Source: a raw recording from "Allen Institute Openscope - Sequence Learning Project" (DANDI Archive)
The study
Head-fixed mice on a running wheel passively watch 2 s natural movie clips (A, B, C) while two-photon imaging covers four visual cortical areas at two depths each, before, during and after training on the fixed order A-B-C. It asks whether cortical neurons come to predict a learned sequence, and whether this is common to several areas.

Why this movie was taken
It is one of many recordings, not chosen for its content; here clips and grey screen come in random order, with no earlier training on record. Awake male mouse 703100 (Cux2-CreERT2;Camk2a-tTA;Ai93), V1, 185 µm deep, 35 min into the session. GCaMP6f in upper-layer excitatory neurons brightens when a cell fires. Left: fluorescence. Right: dF/F against each pixel's clip median, 0 to +28%; decreases show black. 142 frames over 59.26 s (about 0.42 s apart), each averaging 4 raw frames; 1.2 µm pixels. Smoothed; flickering speckle is noise. Onsets (s): A -1.2, 2.8, 8.8, 12.8, 14.8, 20.8, 22.8, 24.8, 30.8, 38.8, 40.8, 56.8, 58.8; B 4.8, 16.8, 18.8, 26.8, 36.8, 48.8; C 34.8, 42.8, 46.8, 54.8; grey 0.8, 6.8, 10.8, 28.8, 32.8, 44.8, 50.8, 52.8. Running is mostly 19-41 cm/s, but 8-10 at 18-24 s.

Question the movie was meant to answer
Which cells, if any, change brightness, when, and does this relate to clip, grey screen or running?

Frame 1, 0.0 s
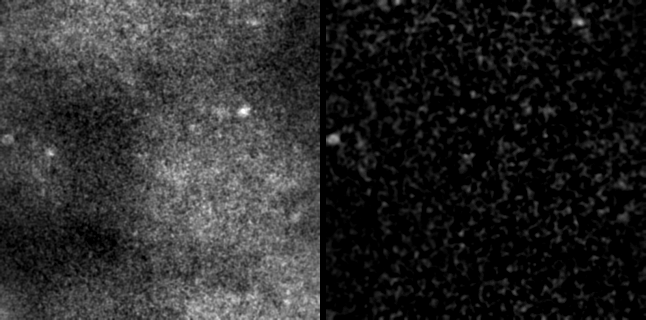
These are layer 2/3 pyramidal neurons of primary visual cortex, whose Cux2-driven GCaMP6f binds the calcium that enters with each burst of spikes. The indicator rises within tens to hundreds of milliseconds and decays over several hundred, so at 0.42 s per frame a response appears as a bout of firing, not single spikes. Thalamic input and local recurrent excitation drive these cells, inhibition keeps most of them quiet, and in mouse V1 generally, running raises visual gain. With clips and grey in random order, the recording can test which cells prefer a clip, grey or running, but it holds no trained order to predict.

Clip A has been on for 1.2 s and the mouse is probably running, as it does for most of the minute. Activity is sparse: one cell at the lateral edge of the field stands clearly above its own median, and a smaller spot near the upper margin does so more weakly. The brightest compact spot shows no matching dF/F rise, so its brightness is probably steady, from strong expression or high resting calcium. The close-up region holds only noise-like speckle. Broad dim zones in the neuropil probably lie beneath light-absorbing surface vessels. One frame cannot tie either active spot to clip A.

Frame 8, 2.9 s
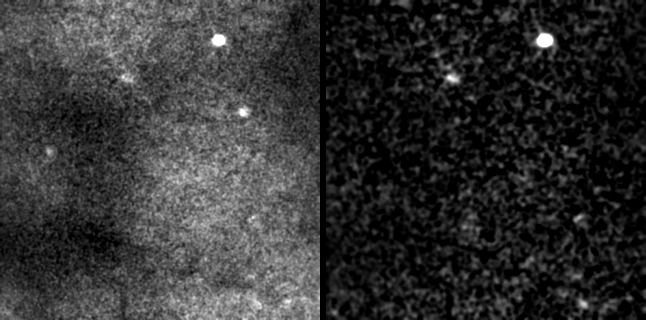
One pyramidal neuron near the upper margin enters a strong bout of firing during the grey screen. It is silent at 0.8 s, when grey begins, clearly active by 1.7 s, then stays above the display's +28% ceiling through 2.9 s, hiding its true peak. Such persistence exceeds what one brief GCaMP6f transient usually gives, so repeated bursts probably keep reloading its calcium. A short process lights up beside the soma at 2.1-2.5 s, probably a proximal dendrite carrying spike-driven calcium. Grey onset, clip A's offset or spontaneous firing could each explain this; one trial cannot separate them.

A second cell brightens only at 2.9 s, just as clip A returns, with two weaker cells in the lower half and a field-wide dF/F rise that is probably neuropil input. About 0.1 s after onset is early for cortex, but the frame averages about 0.4 s and probably runs on past onset, so visual drive is plausible. The edge cell had already faded by 0.4 s, still within clip A, while a dim cell near the field's centre lit briefly. The steady compact spot is unchanged, supporting its high baseline.

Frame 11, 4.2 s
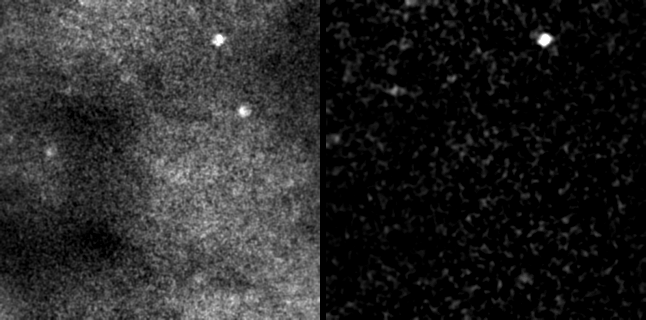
The second cell fires a short burst as clip A returns, then falls quiet while the clip is still playing. Its calcium signal peaks at 3.4 s, about 0.6 s after clip onset, dims by 3.8 s and is nearly gone at 4.2 s. That decline fits GCaMP6f unbinding calcium after spiking largely stops. The cell may prefer a feature early in clip A, with inhibition or adaptation then ending its response, though a chance burst is equally possible. Clip A's next start, at 8.8 s, is the first real test.

The cell near the upper margin stays above the ceiling from grey into the clip, so its activity does not end with grey. Its bright footprint shrinks slightly by 4.2 s, suggesting calcium is starting to fall; continued bursts or slow clearance from a very large peak could sustain it. The slight field-wide rise subsides as the clip continues, so it gives no sign of sustained clip-driven neuropil activity.

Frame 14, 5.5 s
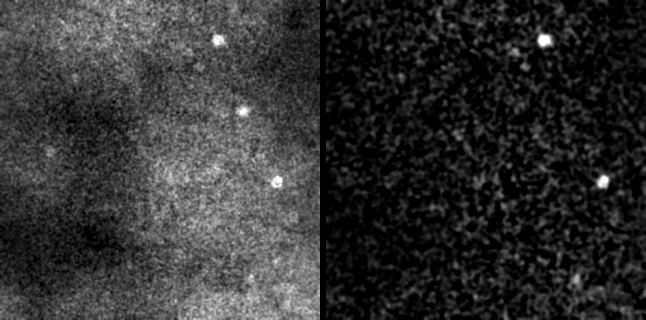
A third pyramidal neuron fires strongly just after clip B replaces clip A. It is silent at 5.0 s and above the dF/F ceiling at 5.5 s, so its calcium rises about 0.2-0.7 s after B begins, a plausible visual latency. Its soma appears as a ring because GCaMP6f fills the cytoplasm but is largely kept out of the nucleus. The neuron may be driven by a feature early in clip B; the repeat of B at 16.8 s will test this against chance firing.

The cell near the upper margin stays above the ceiling across grey, A and B, so no single stimulus explains its activity. Its soma dims slightly in raw fluorescence, suggesting slow calcium decline hidden by that ceiling. Another cell at the upper edge brightens briefly at 4.6 s, late in A, then fades.

A faint field-wide rise returns at 4.6 s, as A ends, and roughly doubles by 5.5 s, so B probably adds neuropil input to something that began earlier, such as late-A drive or arousal. The steady spot keeps its place, which makes tissue movement a poor explanation.

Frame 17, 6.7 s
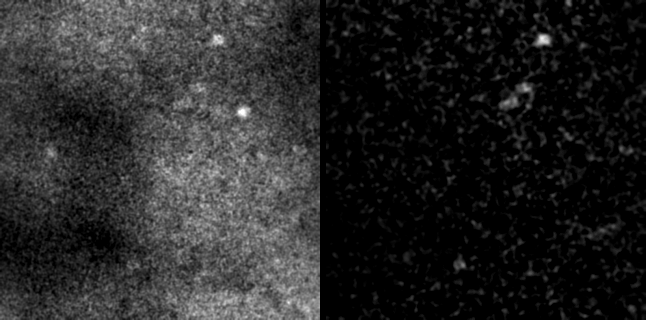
Clip B's activity moves to a different neuron while the first falls quiet. The third cell's calcium drops from above the ceiling at 5.5 s to near background by 5.9 s, with B still playing. That fits a brief burst and GCaMP6f's fast decay; the steady bright spot holds its place and brightness, so a focal shift is unlikely.

A fourth neuron, between the upper-margin cell and the steady bright spot, fires about 1.5 s into B: absent at 5.9 s, above the ceiling at 6.3 s and weak by 6.7 s. The two cells may respond to different moments of the clip, but chance bursts would look the same until B repeats. A faint patch beside the fourth cell at 6.7 s may be a process or another weakly active cell.

The upper-margin cell finally dims, so firing has probably slowed enough for calcium clearance to win, about 5 s after it began. The field-wide rise also recedes by 6.7 s, just before the switch to grey, suggesting less neuropil drive.

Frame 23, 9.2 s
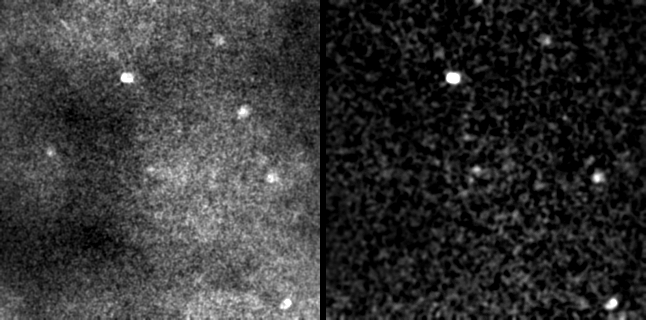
Clip A's return ends a quiet grey period and brings back the neuron that fired to A at 2.9-3.8 s. That cell lies left of the upper-margin cell; it is barely visible at 8.8 s and far above the ceiling by 9.2 s, at the same place and nearly the same phase as before. It stayed silent through the B and grey in between, so A is now a plausible driver. Two more cells are newly bright toward the right edge and the lower corner; the right-edge one lies about 8 µm from the earlier B cell and is probably its neighbour. Rising within 0.4 s of onset fits visual drive, perhaps shared excitation from A's first frames.

For most of grey, only the upper-margin cell is clearly active; its calcium recovers slightly at 7.6 s and then fades, so it probably fired a little more before clearance took over. A small spot near the field's centre flashes at 8.4 s and is weak by 8.8 s, before A could have driven it.

A field-wide rise again accompanies A, as at 2.9 s, which favours synchronous neuropil input; the steady spot does not shift.

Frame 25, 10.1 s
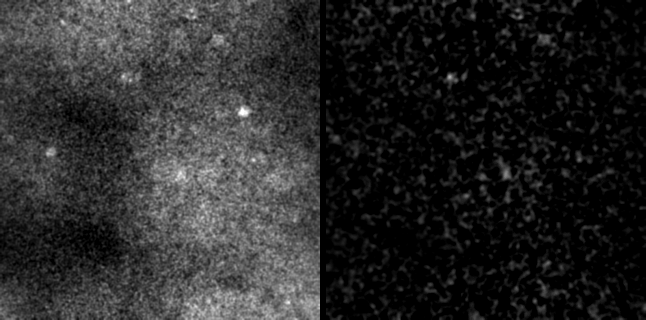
The group of neurons that fired together at clip A's start falls quiet while A is still playing, but not in step. The lower-corner cell has mostly faded by 9.7 s. The cell that fired to both A presentations is dimming by then and leaves only a weak trace at 10.1 s, much as it faded within about a second of A's previous start. The right-edge cell instead peaks at 9.7 s, alongside a smaller lit patch that may be a proximal dendrite or a neighbour, then disappears into background one frame later.

This pattern suggests brief bursts at slightly different moments in A's first second, perhaps cut short by local inhibition, adaptation or the passing of a preferred feature. The right-edge cell's loss is steep, but the steady bright spot keeps its place and brightness, so a focal shift is unlikely.

The field-wide rise also subsides, as it did after A's start at 2.8 s, consistent with a transient onset-linked input. Clip A at 12.8 s will test whether these same cells return.

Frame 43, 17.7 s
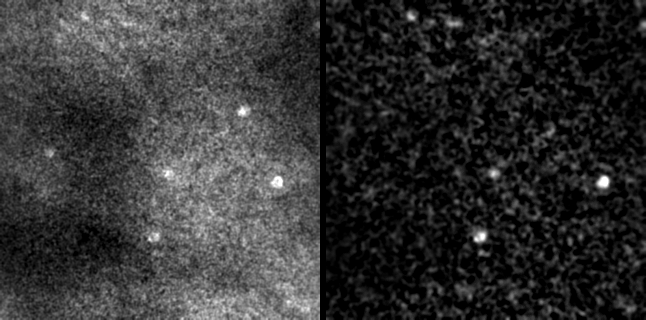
The cell left of the upper-margin cell is now the strongest candidate for clip A. It is silent late in grey at 12.6 s, saturates at 13.0-13.4 s, falls by 13.9 s, then is above the ceiling again 0.3 s after A restarts and weak by 16.4 s. With 2.9 and 9.2 s, this makes four of four A starts in the recording so far, and none in grey or B. The right-edge cell also returns, 0.6 s into the first of these two As, together with a smaller cell to its left. From 16.0 s, late in A, a neighbour of the main cell fires strongly, perhaps driven by a later feature.

The lower-corner cell fires at both A starts, but also lights up at 11.3 s in grey, so it is less selective. The upper-margin cell stays faint in that grey period, weakening grey as its driver.

At 17.2-17.7 s, in B, a different set is active. Its strong ring-shaped soma lies where the B cell lit at 5.5 s, so this neuron has now fired early in both B presentations. The field-wide rise returns at A's two starts and at 17.7 s, probably neuropil input soon after clip onset.

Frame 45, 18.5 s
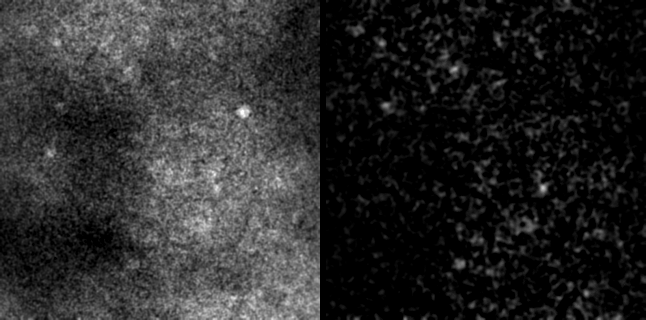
The group of neurons active in clip B falls quiet before the clip ends, again not in step. The right-edge cell, above the ceiling 0.9 s into B, is weak by 18.1 s, while the cell below the field's centre strengthens and seems to peak then. The central cell fades more gradually. All three are at or near background by 18.5 s, so they probably fired at slightly different moments of B, and inhibition or the passing of preferred features may have ended the bursts.

The lower cell's loss within one frame is steep for GCaMP6f. Neuropil dF/F also falls, especially in the lower left, while faint new spots and a dim ring-shaped soma appear. Running slows at about 18 s, so reduced locomotion-related drive is possible, but a small focal shift as the animal slows could look the same. The steady bright spot persists, which argues against a large shift. B restarts at 18.8 s, an immediate repeat test, though at slower running.

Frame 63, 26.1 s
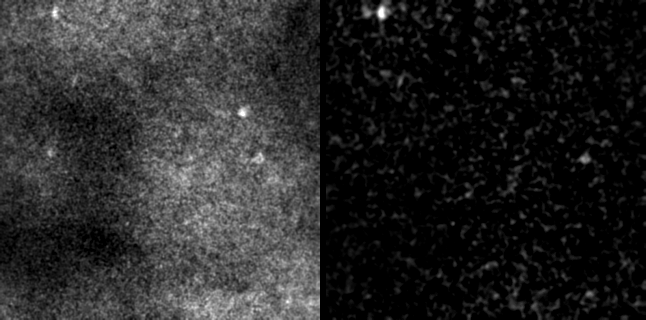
Clip A, shown three times in a row, brings its responders back only gradually. In the first A, with the mouse at 8-10 cm/s, the clip-A cell and its right-side partner are silent and the diffuse onset rise is missing, as it largely was for B's repeat at 18.8 s. In the second, the clip-A cell fires weakly at 23.1 s and the right-side cell at 23.5 s; in the third, both return, at 25.2 and 25.6 s. Lower visual gain at slow running, as known from other V1 recordings (PMC5030095), could explain the gap, but recovery starts before running climbs to 34 cm/s after 24 s. Failure by chance is as likely, since V1 cells answer movies with well-timed but stochastic bursts (PMC8397750).

Other cells do not repeat. A neuron at the upper margin fires hard 1.5 s into the first A (22.3 s) and is silent near that phase in the third (26.1 s), when another upper-margin cell far to its side is bright. A cell near the lower right corner fires at 23.1 s. The strong upper-margin burst came during slow running, so fast locomotion is not required.

The B cell of 5.5 and 17.7 s stays silent through B's repeat, which weakens its selectivity or shows the same slow-running loss.

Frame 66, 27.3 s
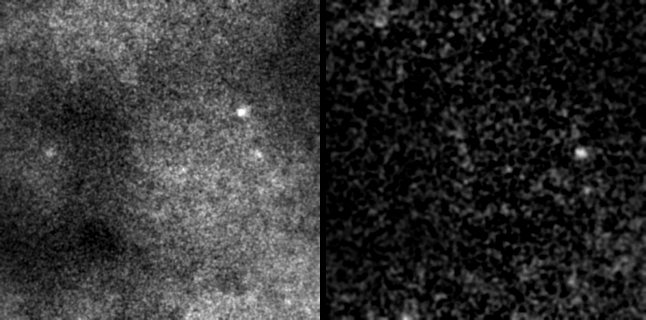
Firing passes from the upper-margin cell to a right-side neuron as clip A gives way to B, but B probably did not start the handover. The upper-margin cell keeps a little over half of its calcium signal at 26.5 s and about a third at 26.9 s, then reaches background by 27.3 s, so it fired a brief burst late in A followed by clearance over about a second. The right-side neuron is already weakly active at 26.1 s. It strengthens at 26.9 s, about 0.1 s after B begins, and stays bright at 27.3 s. A late feature of A, or spontaneous firing, could have started this activity, with B perhaps adding to it. Its lit area changes from irregular to compact and moves slightly, so a small tissue shift may contribute.

Diffuse dF/F rises from 26.9 s and spreads more widely by 27.3 s, again fitting onset-linked neuropil input, though renewed running could contribute. A cell at the lower margin also brightens 0.5 s into B; this is a plausible visual latency, but it is a single trial.

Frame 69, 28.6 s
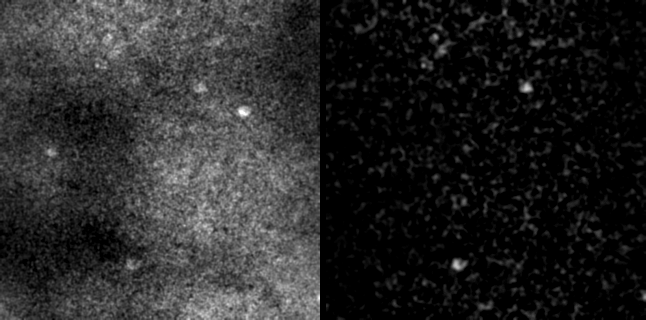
Clip B's activity continues as a relay through sparse pyramidal neurons. The right-side neuron drops to a weak trace by 27.7 s and the lower-margin cell falls silent, as two close neighbours near the upper margin fire together, about 0.9 s into B. Their matched rise and shared decline through 28.6 s suggest common input, although one spot could be a process of the other cell.

A neuron between that pair and the steady bright spot fires at 28.2 s, 1.4 s into B, and is only slightly dimmer by 28.6 s. It lies exactly where the fourth cell fired 1.5 s into B at 6.3 s, so the same neuron has now burst at this moment of the clip twice, although it was silent there in the two Bs between. That makes it an unreliable late-B responder. Two separate lower-field neurons also fire: a dim one at 28.2 s, 1.4 s into B, and a stronger one a little above it at 28.6 s. Both begin before grey, so grey is unlikely to be their trigger.

Diffuse dF/F is broadest at 27.7 s and low by 28.6 s, again fitting transient neuropil drive early in a clip.

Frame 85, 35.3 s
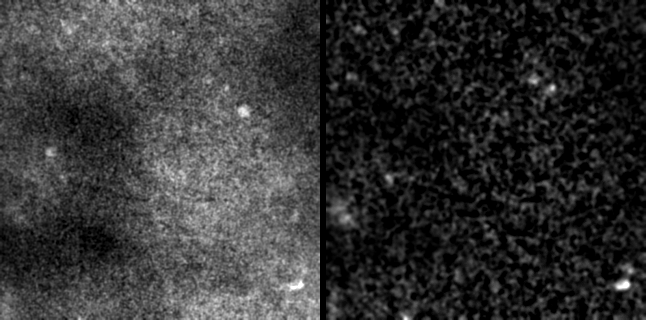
The clip-A cell answers A again before clip C makes its first appearance. It is above the ceiling at 31.1 and 31.5 s, 0.3-0.7 s into A, and fading at 31.9 s; its right-side partner and the smaller cell between them join at 31.5 s. The same upper-field cell has now fired in seven of the nine A presentations that started within the recording, though not in B or grey, so visual drive is far likelier than chance.

At 35.3 s, 0.5 s into C, a cell near the lower right corner is above the dF/F ceiling. It also fired at 23.1 s early in A, so it is not exclusive to C, and the lower-margin cell active with it lit in B at 27.3 s. Two weaker, closely spaced spots light near the late-B cell but are offset from it, so they are different cells. C at 42.8 s can test these responses. Broad dF/F rises too, extending the onset-linked neuropil pattern to a third clip. A left-edge patch is not C-specific: it is already faint at 34.0 s and also appeared at 30.7 s, both in grey.

Grey itself recruits few cells: almost none at 29.8 and 33.2 s, and two by 30.7 s, too early for A to be a likely cause.

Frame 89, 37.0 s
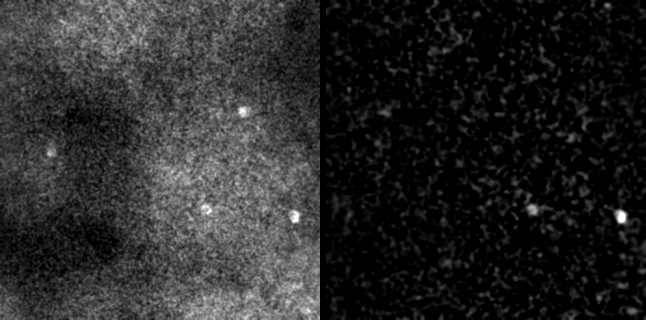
Clip C passes its activity from cell to cell, and two other neurons are firing by 37.0 s, as B begins. An upper-central neuron, silent at 35.3 s, exceeds the dF/F ceiling 0.9 s into C, stays strong at 36.1 s and is weak by 36.6 s: a brief burst followed by calcium clearance. The lower-right-corner cell fades over the same period, so these cells probably fire at different moments of C. One of the two weak, closely spaced spots dims, then brightens again 1.8 s into C, perhaps firing a second time to a later feature.

By 37.0 s a right-side neuron is above the ceiling and a ring-shaped soma below the field's centre is moderately active; both were silent at 36.6 s. At 0.2 s into B, visual drive is possible, but a response to late C, to C's offset or chance firing would look similar. They lie tens of micrometres from B's cells at 17.7 s, so they are different neurons, and the earlier B cell is silent here. Diffuse dF/F falls during C and has not yet risen with B. The left-edge patch fades gradually, consistent with activity not tied to C.

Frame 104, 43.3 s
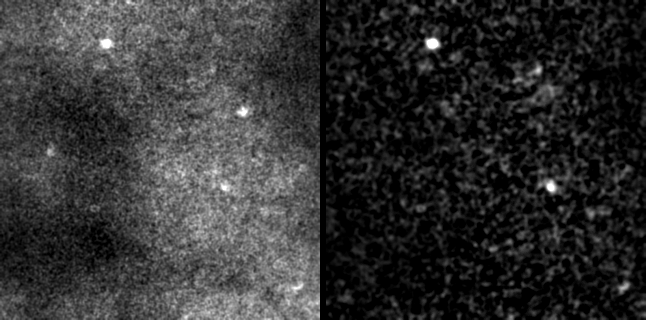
Clip A recruits two partly separate sets in its back-to-back presentations. An upper-field neuron is moderately active 0.3 s into A at 39.1 s, near background at 40.3 s, then above the ceiling 0.4 s after A restarts and weak by 42.0 s. It lies about 25 µm from the usual clip-A cell, which stays silent in both, though this neighbour also fired with it early in A at 23.1 s. The right-side A cell returns both times, 0.7-0.8 s in. The cortex thus answers A with a small pool of repeatable neurons, of which a different subset fires each time.

Clip C again engages other cells. An upper-left neuron, active at 40.8 s as the first A ended, is above the ceiling by 42.9 s, almost too early for C to have driven it, and stays bright at 43.3 s, when a cell right of the field's centre joins. Activity near the lower right corner is weak at 43.3 s, so C selectivity there gains little support yet.

Both neurons active at B's start are silent by 37.8 s, while a dim lower-field cell fires 1.0 s into B where one fired 1.4 s into the previous B. Diffuse dF/F rises early in B, A and C and falls late in each A, strengthening onset-linked neuropil drive.

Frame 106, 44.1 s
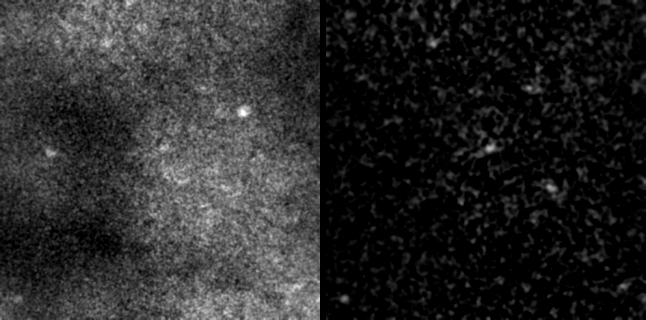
Clip C recruits a second wave of pyramidal neurons about 0.9 s in, and most of the network is quiet again by 1.3 s. The upper-left and right-of-centre cells that led at 43.3 s are already dimming at 43.7 s, as an upper neuron and one near the field's centre newly fire strongly, with a weaker cell at right. The upper burst comes at the same phase as the upper-central one in the previous C, but about 60 µm away: it is the neuron that fired late in B at 6.3 and 28.2 s, so that cell is not exclusive to B. The previous C's upper-central cell stays silent, so C does not drive it every time.

The lower-right-corner cell strengthens at 43.7 s, its second C response, although it was faintly active beforehand.

By 44.1 s only weak traces remain, and diffuse dF/F has dropped with C still playing. Sideways smearing at 43.7 s shows that the tissue moved briefly, but the steady bright spot is back in place and nearly full brightness at 44.1 s. Local inhibition or a passing feature therefore explains the shared loss better than movement.

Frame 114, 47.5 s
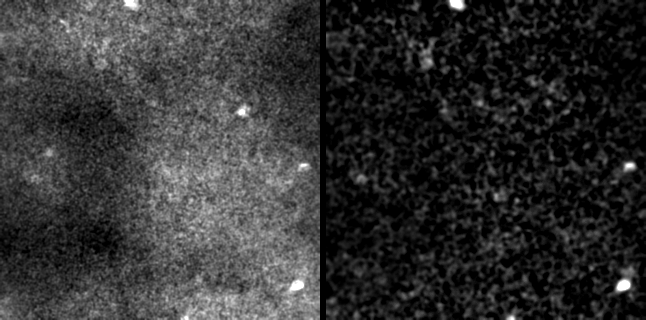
The lower-right-corner neuron is now the best candidate for clip C. It is silent in grey at 46.2 s, faint 0.3 s into C at 47.1 s and above the dF/F ceiling by 47.5 s, making this the third C presentation in which that cell fires early. This time it has no activity before the clip, which strengthens visual drive as the explanation, though it also fired once early in A at 23.1 s. A lower-margin cell, not the one of the first C, brightens too, and a right-edge cell joins, but the strong upper-left cell of the second C does not clearly return. C therefore probably recruits a small reliable core plus variable partners.

At 45.0 s, 0.2 s into grey, the pair that lit at the end of the first C (37.0 s) fires again, more weakly. Following C both times, once into B and once into grey, it probably responds to C's last moments or its offset. By 45.8 s an upper-margin neuron and a lower-field one are firing. The lower cell is gone by 47.1 s, while the upper one stays bright into C, probably through repeated bursts unrelated to the clip. Diffuse dF/F is low in grey and rises after C begins, again fitting onset-linked neuropil input.

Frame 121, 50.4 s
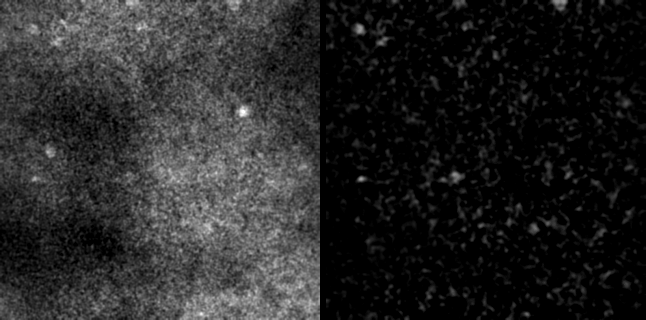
Clip C's activity again passes to an upper-central neuron, then decays into a weakly active B presentation. That neuron is at most faint 0.7 s into C, above the dF/F ceiling at 1.1 s and nearly gone by 48.3 s. It is the cell that burst 0.9 s into the first C; it was silent in the second, so two of three presentations make visual drive by one moment of C likely but not certain. The lower-right-corner candidate fades over about a second while C continues, as expected when firing slows and calcium clears. The right-edge cell drops sooner.

As B starts, the cell below the field's centre is bright for the third time at the end of a C (37.0, 45.0 and 48.8 s), so late C or its offset explains it better than B. In B itself, a dim lower-field cell fires 1.2 s in, as it did 1.0-1.4 s into the two previous Bs, and a neighbour just below the late-C cell is moderately active. These are B's most repeatable responses, though weak; the earlier strong B cells, including the late-B one, stay silent. Diffuse dF/F rises modestly, peaking 0.8-1.2 s into B, and is low by 50.4 s.

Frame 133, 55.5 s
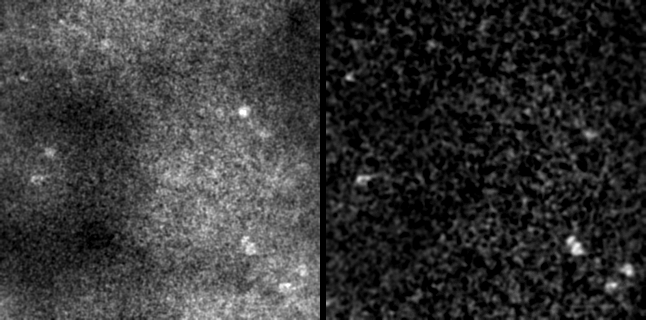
Clip C recruits activity near the lower right corner again, but not from the earlier candidate. That area is silent late in grey at 53.8 and 54.6 s. By 55.5 s, 0.7 s into C, two spots are bright on either side of the corner cell, which itself stays near background, so its record falls to three of four C presentations. The upper of the two sits where a weaker spot lit 0.5 s into the first C, so it may be a C responder of its own. A close pair of spots to their upper left is also strong, perhaps two cells with common input or one cell with its dendrite. Broad dF/F rises from low grey levels, again fitting onset-linked neuropil drive.

Grey is not always quiet: at 52.1 s, 1.3 s in, several spots are active and a thin process right of centre, about 35 µm long, exceeds the ceiling. It keeps its shape and place at 53.0 s while dimming, and the steady bright spot is not smeared, so it is probably a dendrite with spike-driven or local calcium rather than motion blur. A spot near the upper margin also lights, but far from the C-linked upper-central cell, which stays silent in grey.

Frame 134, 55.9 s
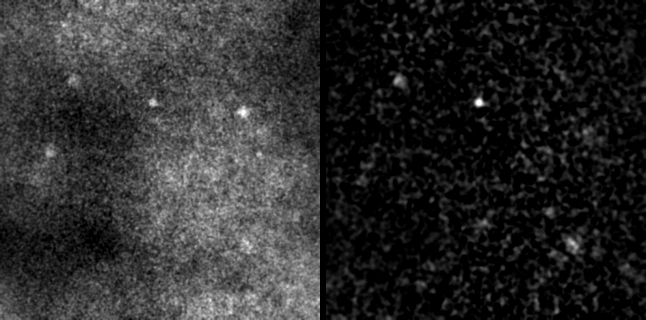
Clip C again hands its activity to an upper-central neuron, now the strongest candidate for a response to one moment of the clip. It is silent 0.7 s into C and above the dF/F ceiling by 1.1 s, the same step as in the previous C. The burst lies at the same place as those at 35.7 and 47.9 s, so one neuron has fired 0.9-1.1 s into three of the four C presentations, missing only the second, and never in A, B or grey. Chance would rarely match that. An upper-left neuron joins more weakly.

The early responders fall quiet meanwhile: the two spots near the lower right corner drop to faint traces or background, and the left-side patch fades. The close pair dims together into one soft patch, fitting shared input or one cell with its dendrite. Diffuse dF/F also falls while C continues. Inhibition or a passing feature could end this firing, and the steady bright spot keeps its place, so a sideways shift is not the cause.

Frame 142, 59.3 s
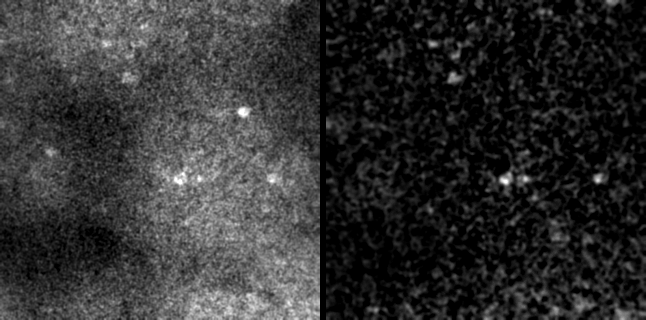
Clip A, shown twice at the end, recovers its familiar cells only on the second showing. At 59.3 s, 0.5 s in, the right-side A cell and its smaller partner fire again, and the main clip-A cell in the upper field returns weakly; all three were silent in the A before. A neuron just below the field's centre fires about 0.4 s into both, moderately at 57.2 s and more strongly at 59.3 s, but it was quiet in every earlier A, so it is a weaker candidate. A lower-margin cell active early in several previous As fires at 57.2 s, and a left-edge cell fires only in the first.

An upper-left neuron is above the dF/F ceiling at 58.8 s and almost gone by 59.3 s. It also lit at 40.8 and 42.9 s, each time about 2 s after an A began, so it probably responds late in A or at its end, though unreliably. The C-linked upper-central cell fades before C ends.

Diffuse dF/F again falls late in A and rises after its restart. Over the minute, clip onset explains activity better than running or grey: a few neurons repeat with one clip, while most bursts vary. Few repeats limit that conclusion.

